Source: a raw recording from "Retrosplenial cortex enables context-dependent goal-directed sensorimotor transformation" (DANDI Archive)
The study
Thirsty head-fixed mice learn to lick for water after a brief whisker deflection in only one of two background noises. The authors ask how context changes cortical activity between sensation and movement.

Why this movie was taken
One of many widefield sessions; this excerpt was not chosen for its content. Awake mouse PB205, left dorsal cortex through the skull; jRGECO1a, brighter means more population calcium. Probably no ChR2 (genotype inferred), so the laser is probably a light-only control. One dF/F panel: anterior right, lateral up, midline along the bottom. Four 5 s trials in brown noise are joined, with jumps at 5, 10 and 15 s; 0.1 s per frame (5 raw frames averaged). Trials: 1 s no stimulus, laser at x 72%, y 74%; 6 s whisker deflection, laser just off the left edge; 11 s no stimulus, laser at x 83%, y 74%; 16 s no stimulus, laser off the left edge, first lick about 16.2 s. Each laser lasts 1 s. Approximate sites (x, y %): whisker S1 36,42; tongue/jaw S1 61,41; whisker M1/M2 70,81; retrosplenial 43,90. Pixels 27.8 µm; each pixel's 25th percentile subtracted. Blood volume and movement also alter brightness; a bright spot under the laser is artefact. Single cells are unresolved.

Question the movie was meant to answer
Does cortical fluorescence change around the whisker deflection, laser periods or lick, and if so where and when?

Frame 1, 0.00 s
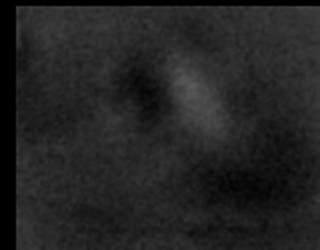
The left dorsal cortex is seen here through the skull as summed calcium in many neurons: jRGECO1a brightens when spiking opens calcium channels, and diffuse neuropil probably contributes strongly. In mice generally, a whisker deflection travels through brainstem and thalamus to whisker S1, which excites secondary somatosensory and whisker motor cortex within tens of milliseconds; licking engages orofacial sensory and motor areas. Because the background noise decides whether a deflection earns water, cortex must link the same touch to action or to restraint. These four brown-noise trials test for responses to touch, light and licking, though the excerpt alone cannot show whether this context is the rewarded one.

Before any scheduled event, the cortex is quiet but not uniform. An oblique band over tongue/jaw S1 sits modestly above its own low reference level, so orofacial populations are probably somewhat more active, perhaps from small mouth movements or spontaneous activity; blood volume could also contribute. Tissue between this band and the whisker S1 centre is low, as is frontal cortex around and just anterior-lateral to whisker M1/M2. Whisker S1 itself shows no strong focus. Since each pixel has its own baseline, darkness means near or below that baseline, not silent neurons or proven inhibition.

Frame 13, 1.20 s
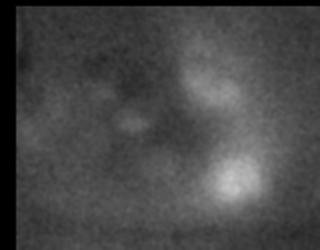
Before the laser, orofacial populations swing between low and raised activity within 0.1–0.2 s, without any delivered touch. At 0.1 s their calcium falls below reference across lateral S1, tongue/jaw S1 and frontal motor cortex, and by 0.3 s a bright band has already risen anterior-lateral to tongue/jaw S1. The active band lies posterior-lateral to it at 0.4 s and near its centre at 0.6 s; lateral S1 dips again at 0.7–0.9 s before activity returns anterior-lateral at 1.0 s. So "quiet" undersold the baseline: these areas are spontaneously active, probably through recurrent cortical and thalamic input or small face movements. Blood volume changes too slowly to be the main cause of swings this fast.

By 1.2 s the orofacial focus has strengthened and a small patch stands out just medial to the whisker S1 centre. Both have weaker precursors at 1.0 s, so they may continue ongoing activity, though they could also reflect arousal if the mouse noticed the light. The brightest spot, near whisker M1/M2, coincides with the laser and cannot be counted as neuronal activation. Much of cortex also brightens; scattered laser light could contribute, so a global calcium rise is unproven.

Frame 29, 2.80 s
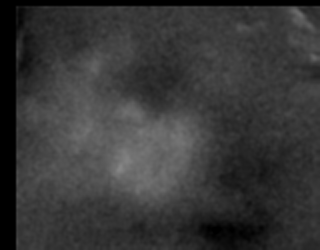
Orofacial and lateral S1 activity is brief and shifting. It peaks at 1.3 s in lateral S1 between the whisker and tongue/jaw centres, then collapses, so that by 1.5 s tongue/jaw S1 is below reference. A smaller focus appears posterior-lateral to tongue/jaw S1 by 2.0 s, lies further posterior at 2.3 s and is gone by 2.5 s. Because the first burst and the wider brightening fade while the laser is still on, steady scattered light is a weaker explanation for them than I suggested. The spot near whisker M1/M2 lasts through the laser period and almost vanishes by 2.3 s, as an artefact should.

About 0.4 s after the laser ends, a larger population becomes active. Calcium rises between whisker S1 and retrosplenial cortex, probably in limb/trunk S1 and neighbouring parietal cortex, then spreads toward posterior-lateral whisker S1 by 2.8 s, while frontomedial cortex stays low. Body movement could drive this through sensory feedback; sharp edges at the anterior-lateral corner suggest some motion. Laser offset or spontaneous activity could also contribute, and the dark strip near the midline may be vascular.

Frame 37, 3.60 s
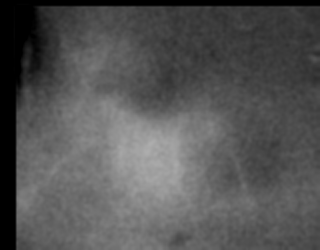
The population between whisker S1 and retrosplenial cortex stays active for over a second and then recruits more tissue. Its calcium nearly plateaus until 3.2 s, climbs from 3.3 s and is strongest at 3.6 s, with an arm reaching anteriorly toward medial tongue/jaw S1. jRGECO1a signals from a single brief volley should already be decaying, so continued spiking is likely. The position fits limb/trunk S1 and adjoining parietal cortex, probably driven by proprioceptive and tactile feedback from body movement, perhaps amplified by arousal.

By 3.5–3.6 s posterior and medial cortex brighten too, frontal cortex less, while lateral cortex between the two S1 areas stays comparatively low. Fine vessel-like lines and a dark posterior-lateral edge at 3.6 s suggest the brain has shifted, supporting movement but making the late widespread rise less certain as calcium. The dark midline strip and anterior-lateral edges fade together by 3.5 s, so that strip may be a displaced vessel rather than a change in blood volume. No touch was delivered.

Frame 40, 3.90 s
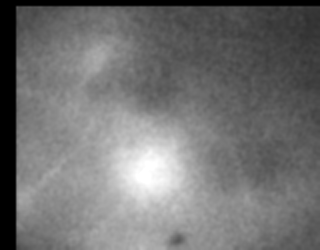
The population between whisker S1 and retrosplenial cortex now fires much more strongly and from a more compact core. From 3.6 s its calcium rises at every step, and the peak settles medially, where hindlimb or trunk S1 probably lies. A new spiking volley seems to be added to the earlier activity. Sensory feedback from a leg or trunk movement is a plausible cause, but the body is not shown.

The dark posterior-lateral edge shrinks at 3.8 s and is gone by 3.9 s, so the brain is probably returning to position. The focus keeps growing meanwhile, which makes brain displacement a poor explanation for it. Fine vessel lines persist, so some offset remains.

A smaller elongated patch also strengthens posterior-lateral to whisker S1, perhaps in secondary somatosensory or auditory cortex, possibly recruited by the same movement. The whole field brightens as well: retrosplenial cortex gains about half as much as the core and frontal-lateral cortex about a quarter. The somatosensory burst therefore rides on a cortex-wide rise, which arousal, blood volume or the brain's return could supply. All this occurs with no touch and nearly two seconds after the laser.

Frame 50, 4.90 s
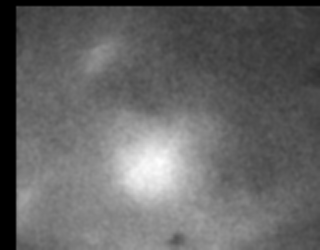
Limb/trunk S1 and neighbouring parietal cortex fire in at least two volleys. Calcium falls from its 3.9 s peak to a dimmer, broader patch at 4.4 s, rebounds steeply by 4.6 s, stays high at 4.7 s and is declining at 4.9 s. The slow fall fits indicator decay as spiking drops; the fast rise needs fresh synchronous spiking, probably sensory feedback from another movement.

The second volley recruits a partly different population. Its peak lies slightly more anterior and an arm extends anterior-laterally, perhaps into forelimb S1, before the peak returns by 4.9 s. The dark midline spot barely moves, so brain displacement does not easily explain this shift. A small patch posterior to whisker S1, perhaps visual cortex, appears only briefly around 4.2 s.

Sharp anterior-lateral edges return from 4.2 to 4.7 s, again suggesting movement. The dark midline strip reappears but has largely gone by 4.6 s, before those edges fade, which weakens my displaced-vessel explanation; blood volume or lower activity remains possible.

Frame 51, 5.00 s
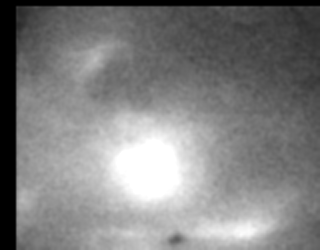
This is a new trial, not a third volley: the recordings are joined at 5 s, so the jump from 4.9 s says nothing about how fast the cortex changed. The same limb/trunk S1 and parietal population is already very active before this trial's laser or whisker deflection, and its core exceeds the display range. Its recurrence without a preceding laser in this trial weakens laser offset as the necessary trigger in the first, and favours self-generated movement, although spontaneous activity remains possible.

More partners appear too. The elongated posterior-lateral patch is stronger, and a bright strip lies along the frontal midline. It occupies the place where a dark strip lay in the first trial, with nearly the reverse pattern, so the midline veins are a likely source; in walking mice these veins lose blood early (PMC11931294), which would let more light through. Medial M2 or cingulate firing could still contribute. Most cortex is brighter than at 4.9 s, least so anterior-laterally, fitting arousal or movement. The whisker deflection at 6 s may therefore arrive in an already active cortex.

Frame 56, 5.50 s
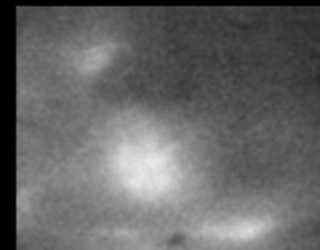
The limb/trunk S1 and parietal population is winding down from a burst that began before this trial's recording. Its calcium falls at every step from 5.0 to 5.5 s with no rebound, which fits falling spiking and indicator clearance and resembles the half-second decline after 3.9 s. As the core drops back into the display range, uneven subregions appear at 5.2–5.4 s and then even out. They may be groups of neurons that were driven more strongly, but clipping hid them earlier, so they are not newly recruited.

The partner areas fade less. The elongated posterior-lateral patch nearly holds its level and becomes more compact as surrounding cortex dims, suggesting some continued input. The frontal midline strip weakens only slightly. Its stable position, beside a dark midline spot that barely moves, makes ongoing brain displacement less likely, but a vascular contribution remains possible.

Cortex broadly dims, fitting waning arousal or movement. If this continues, the 6 s deflection will arrive on a falling baseline, so any response must be judged against that decline.

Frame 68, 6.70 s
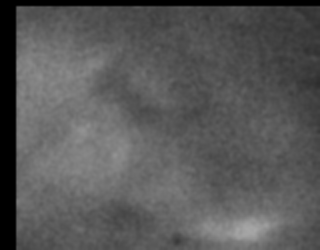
The cortex changes its activity pattern within about 0.1 s of the whisker deflection, but not as a simple whisker S1 response. My predicted falling baseline was wrong: the limb/trunk S1 and parietal population rebounds at 5.8 s and is still strong at 6.0 s. A compact focus on its posterior-lateral edge, medial to the marked whisker S1 centre, is already present by 6.0 s, so it is probably left from that burst. The largest rise at 6.1 s lies instead in lateral S1 between the whisker and tongue/jaw centres, and activity then extends posteriorly, forming a second focus by 6.2–6.3 s. The marked centre gains no focus then, only a slight late rise at 6.5 s.

The lateral S1 rise could be touch-evoked if the approximate map is offset, or could reflect a whisker or face movement. Yet changes of similar size occurred at 5.7–5.9 s, before any touch. The posterior focus probably lies in visual or parietal cortex and might follow seeing the laser, touch-triggered movement or arousal. Sharp anterior-lateral edges at 6.3 s suggest movement.

Both foci merge by 6.5 s and fade by 6.7 s with the laser still on, so steady light scatter explains them poorly. The old burst has collapsed, while the frontal midline strip persists, dimmer.

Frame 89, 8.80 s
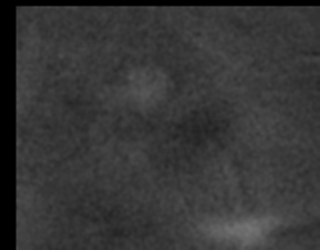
After the laser ends, posterior cortex makes one last, weak rise and then quiets for the first sustained time in this trial. Limb/parietal, visual and retrosplenial populations are low at 7.0 s, rise broadly toward the midline to a brief peak at 7.3 s, then fall through 7.8 s to a low level by 8.1 s. The rise comes after laser-off, so scattered light cannot explain it. It could be a response to the light going off, a late consequence of touch, or spontaneous activity. The marked whisker S1 centre has lost most of its 6.3–6.6 s signal by 7.0 s, so this trial shows no sustained touch response there.

As arousal or movement probably wanes, local activity remains. A patch between whisker and tongue/jaw S1, perhaps a face representation, fires in short bursts: faint at 7.8 s, bright at 8.2 s, low again, bright at 8.6–8.7 s and fading by 8.8 s. A limb/parietal focus at 8.4–8.5 s is almost gone by 8.8 s.

The frontal midline strip fades only slowly, outlasting the posterior activity. That slowness makes a vascular contribution likelier, though sustained firing remains possible.

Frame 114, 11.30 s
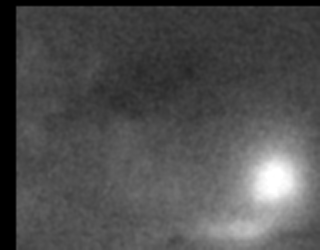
Face and limb/parietal populations alternate at times, with no touch delivered. At 8.9 s tongue/jaw S1 and frontal cortex drop below reference within 0.1 s while a medial limb/parietal focus rises; both states last through 9.1 s and weaken by 9.2 s. The face patch beside whisker S1 then returns at 9.3–9.6 s, weaker than at 8.6 s, while posterior cortex dips. Spontaneous network shifts or separate face and body movements could explain this; it is too irregular to call a rhythm.

Medial somatosensory and parietal cortex rises at 9.9 s, and the new trial at 10 s also starts with it raised. The face patch fires again at 10.4 s, activity reaches tissue near tongue/jaw S1 by 10.6–10.7 s, and by 10.8–10.9 s two weak foci lie medial and posterior to whisker S1.

At 11.3 s, 0.3 s into the laser, medial cortex rises again while lateral S1 is low. The similar pattern at 10.0 s shows it needs no light in this trial, though arousal or scatter may add to it. The intense frontal focus is laser artefact, and its halo obscures nearby M2.

The frontal midline strip brightens with medial cortex at 9.9 s. Midline veins can lose blood early when a mouse starts to walk (PMC11931294), so this fits a vascular source as well as M2 firing.

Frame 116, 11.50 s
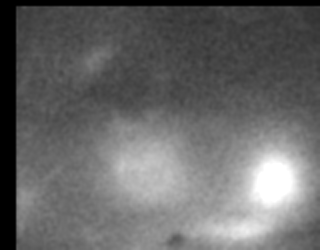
The limb/trunk S1 and parietal population fires a new synchronous volley, the fastest onset in this trial. At 11.3 s its calcium is only diffusely raised. By 11.4 s a broad patch appears with a spur toward whisker S1, and by 11.5 s it fills into a rounder, brighter focus. The elongated posterior-lateral patch, perhaps secondary somatosensory or auditory cortex, rises alongside it, as does a small posterior-medial patch that may be visual cortex. The frontal midline strip brightens too. These partners resemble the 5.0 s burst, so this is probably a recurring body-movement and arousal network, with no touch delivered.

Scattered light explains the focus poorly: it starts over 0.3 s after laser onset and a dimmer gap separates it from the frontal artefact. The artefact's halo also grows, so laser variation could add to the wider brightening. Noticing the light might have triggered a movement, but similar bursts without concurrent laser make it unnecessary. Tongue/jaw and lateral frontal cortex stay low.

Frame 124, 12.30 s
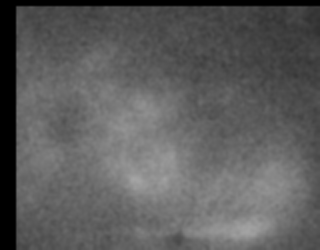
The limb/trunk S1 and parietal volley peaks at about 11.8 s and then winds down as activity spreads posteriorly. Its calcium climbs through 11.6 s, and by 11.8 s an arm extends posterior-laterally while cortex posterior to whisker S1, probably visual or neighbouring association areas, brightens with the elongated patch. Sharp anterior-lateral edges at 11.8 s fit a body movement, with arousal perhaps recruiting the posterior areas.

The core breaks into uneven subregions and fades from 11.9 s, before the laser ends, so its decline is probably falling spiking and indicator clearance. The further drop by 12.2 s may include loss of scattered light.

At 12.3 s a face-S1 patch rises just anterior to the marked whisker S1 centre, where activity was low during the volley, and a pocket posterior to whisker S1 dips. This again resembles a shift from limb to face populations, without touch. A faint frontal glow outlasts the laser; residual artefact and M2 activity cannot be separated.

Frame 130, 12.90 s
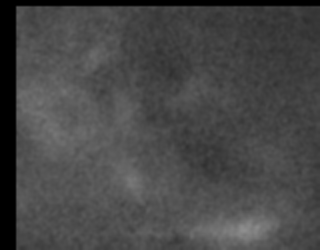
The limb/parietal network keeps winding down, then a small part of it fires again. Calcium falls widely until 12.6 s, and the face patch fades with it, so my limb-to-face shift was overstated. Within 0.1 s a compact medial focus between whisker S1 and retrosplenial cortex brightens, with a weaker surround, while the elongated posterior-lateral patch strengthens through 12.8 s. This looks like a weaker volley in familiar partners, perhaps from a small movement; no touch or laser coincides.

That rise is lost by 12.9 s, rather quickly for indicator clearance alone, so movement or blood volume may contribute. Posterior, probably visual, cortex stays modestly raised, while tissue between limb S1 and M2 falls low and a faint patch appears near tongue/jaw S1.

The frontal glow fades by about 12.6 s, roughly halving every 0.1–0.2 s. The first trial's laser spot faded in the same way, and blue light drives a transient, calcium-independent brightening of jRGECO1a (PMC4846379), so relaxation of this artefact is enough to explain the glow and M2 firing is not needed. The frontal midline strip persists.

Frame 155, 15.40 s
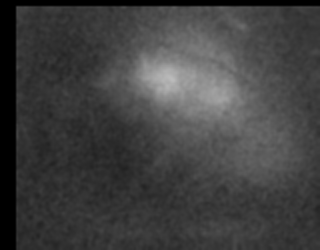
The mouse's orofacial network takes over as the limb/parietal network quiets. Lateral S1 fires weakly at 13.1 s, dips by 13.7 s, and face tissue around whisker S1 and anterior to it brightens at 13.9–14.0 s, with posterior, probably visual, cortex slightly raised. After another dip around 14.4 s, calcium rises in two patches at 14.6–14.8 s, and at 14.9 s a compact focus forms in lateral S1 between the whisker and tongue/jaw centres, spontaneously or from a small mouth or whisker movement.

The new trial at 15 s opens with a stronger focus in much the same place and a weaker frontal partner, probably anterolateral motor cortex, an area tied to lick preparation in other work (PMC8285666). Limb/parietal cortex is low, so not every trial opens in the body network. The somatosensory focus halves by 15.2 s, rebounds at 15.3 s and by 15.4 s has posterior and anterior peaks, while the frontal partner broadens into tongue/jaw motor cortex. Face, jaw or whisker movement is a plausible cause, though fine vessel lines suggest some brain shift. All this precedes the laser and recorded first lick, so neither explains it.

The frontal midline strip fades gradually through 14.6 s and is nearly absent in the new trial.

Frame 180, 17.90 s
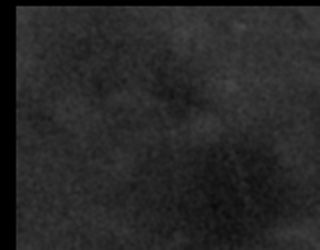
The orofacial sensory and motor network fires in separate bursts through the first lick, then shuts down together. Lateral S1 is bright at 15.5 and 15.9 s, falls sharply at 16.1 s and jumps back within 0.1 s at 16.2 s, as the lick is recorded, peaking at 16.3 s. The frontal partner, probably anterolateral motor and tongue/jaw motor cortex, largely follows it. Since bursts began over a second earlier, mouth movement or lick preparation may precede spout contact; the jump at the lick also fits touch and jaw feedback. Activity collapses again at 16.8 s and bursts once more, with S1 strongest at 17.0 s and frontal cortex at 17.1 s, perhaps through further licking. The posterior glow from 16.6 s overlaps the off-edge laser but outlasts it to about 17.4 s, so scattered light alone does not explain it. Posterior-medial cortex dips only briefly, at 16.4–16.5 s.

S1 loses most of its signal between 17.1 and 17.2 s, and from 17.4 to 17.7 s it and frontal cortex lie below reference while a limb/parietal patch glows at 17.3–17.4 s. This is fast for indicator clearance, whose half-time is 0.11–0.18 s in some jRGECO1a mouse lines (PMC6181368) and longer with viral expression. Firing may have paused through inhibition, with blood inflow or movement perhaps deepening the later darkness. After a brief lateral S1 rise at 17.8 s, frontomedial cortex stays low.

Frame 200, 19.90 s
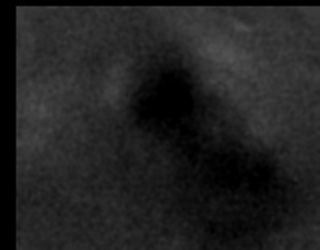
The orofacial network was paused, not switched off: it flips between deep dips and bursts, sometimes within 0.1 s. Lateral S1 and frontal cortex, probably anterolateral motor, rise together at 18.0 s, and the frontal part outlasts S1 to 18.2 s. From 18.3 s lateral S1 sinks while a patch at whisker S1 brightens, strongest at 18.5–18.6 s; by 18.7 s a dark band runs from lateral S1 to frontal cortex. A small focus returns in it at 18.8–18.9 s, a wider zone goes dark at 19.0 s, and at 19.1 s lateral S1 fires the strongest burst of this interval. It spreads anteriorly through tongue/jaw S1 and weakly into frontal cortex by 19.2 s and is gone at 19.3 s. No laser or touch coincides, so renewed licking, whisking or other face movement is plausible.

The same sensory-to-frontal territory is dark at 19.4–19.6 s and, after a brief lateral S1 rise at 19.7 s, again at 19.9 s. The dips at 18.7 and 19.0 s follow no strong burst in the preceding half second, so they are not simple after-effects. Blood-related darkening lags activity by about a second in similar imaging (PMC8285666), too slow for a dip that reverses in 0.1 s. Paused firing through inhibition is therefore a better guess there, while the longer final darkness, which also covers medial cortex, could include blood. Spiking was not measured.

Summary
Neurons in dorsal cortex fire as distributed networks, which jRGECO1a reports as pooled calcium. Two networks dominated these four trials. One centred on probable limb/trunk S1 and parietal cortex, often joined by a posterior-lateral patch. It built from about 2.4 s, peaked at 3.9 s and rebounded by 4.6 s. It was already very active at 5.0 s and peaked again near 11.8 s, with a weaker volley at 12.7–12.8 s. The other joined face, lateral and tongue/jaw S1 to frontal cortex, probably anterolateral and tongue/jaw motor areas. It was active in short bursts, as at 0.3 and 1.3 s, strongest between 15.0 and 17.1 s around the recorded lick, and again at 19.1 s. Its territory fell below reference at 0.1, 17.4–17.7, 18.7, 19.0 and 19.4–19.6 s. Most large events came without delivered touch, so body and face movements, arousal and spontaneous firing probably drove them. Movement was not recorded here, and blood volume contributes to slow changes and perhaps to longer dark periods.

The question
Partly. For the deflection, the largest rise at 6.1 s is in lateral S1 between the whisker and tongue/jaw centres, followed by a posterior focus at 6.2–6.3 s; the focus medial to the marked whisker S1 centre was already there at 6.0 s. Similar-sized changes occurred just before the touch, and one trial with a simultaneous laser prevents calling any of them touch-evoked. For the laser, the bright frontal spots at 1.2 and 11.3 s are artefact, and both fade within about half a second of light-off. The limb/parietal volley from 11.4 s follows light onset, but similar activity at 3.9 and 5.0 s had no concurrent laser. The lick is clearest: lateral S1 and frontal cortex dip at 16.1 s, jump at 16.2 s, peak again at 17.0–17.1 s and are dark by 17.4 s. Yet bursts had occurred from 15.0 s, and a laser overlapped, so cause is unproven. Context cannot be assessed in brown noise alone.

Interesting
1. The orofacial territory repeatedly drops below reference, and some drops reverse in 0.1 s: the dark field at 19.0 s becomes a burst at 19.1 s. Some follow bursts (17.4, 19.4 s); others do not (18.7, 19.0 s). Such speed makes paused firing likelier than inflowing blood for the brief drops; orofacial cortex is known to be suppressed during withheld licking in a related task (PMC8285666). I am confident of the pattern, unsure of the cause. Haemodynamic correction and simultaneous electrical recording would separate them.

2. Body and orofacial networks rarely reach their strongest bursts together: limb/parietal cortex is low at 15.0 s, and tongue/jaw cortex is low at 11.5 s. Yet limb and tongue/jaw signals rise and fall together within the first three trials (correlations 0.7–0.8), and oppose only weakly once the cortex-wide change is removed (about -0.3). Separate movements on a shared arousal signal could explain this without competition. Confidence is low; video of face and limbs, with correlation across many trials, would test it.

3. The frontal midline strip is bright with the body network (5.0, 11.5 s) and fades over seconds, but the same strip is dark during body-network activity at 2.6–3.4 and 4.2–4.3 s. This reversal, and the early blood loss from midline veins in walking mice (PMC11931294), make a vascular source likelier than sustained medial M2/cingulate firing, which is not excluded. Calcium-independent reflectance imaging and two-photon recording there would distinguish them.

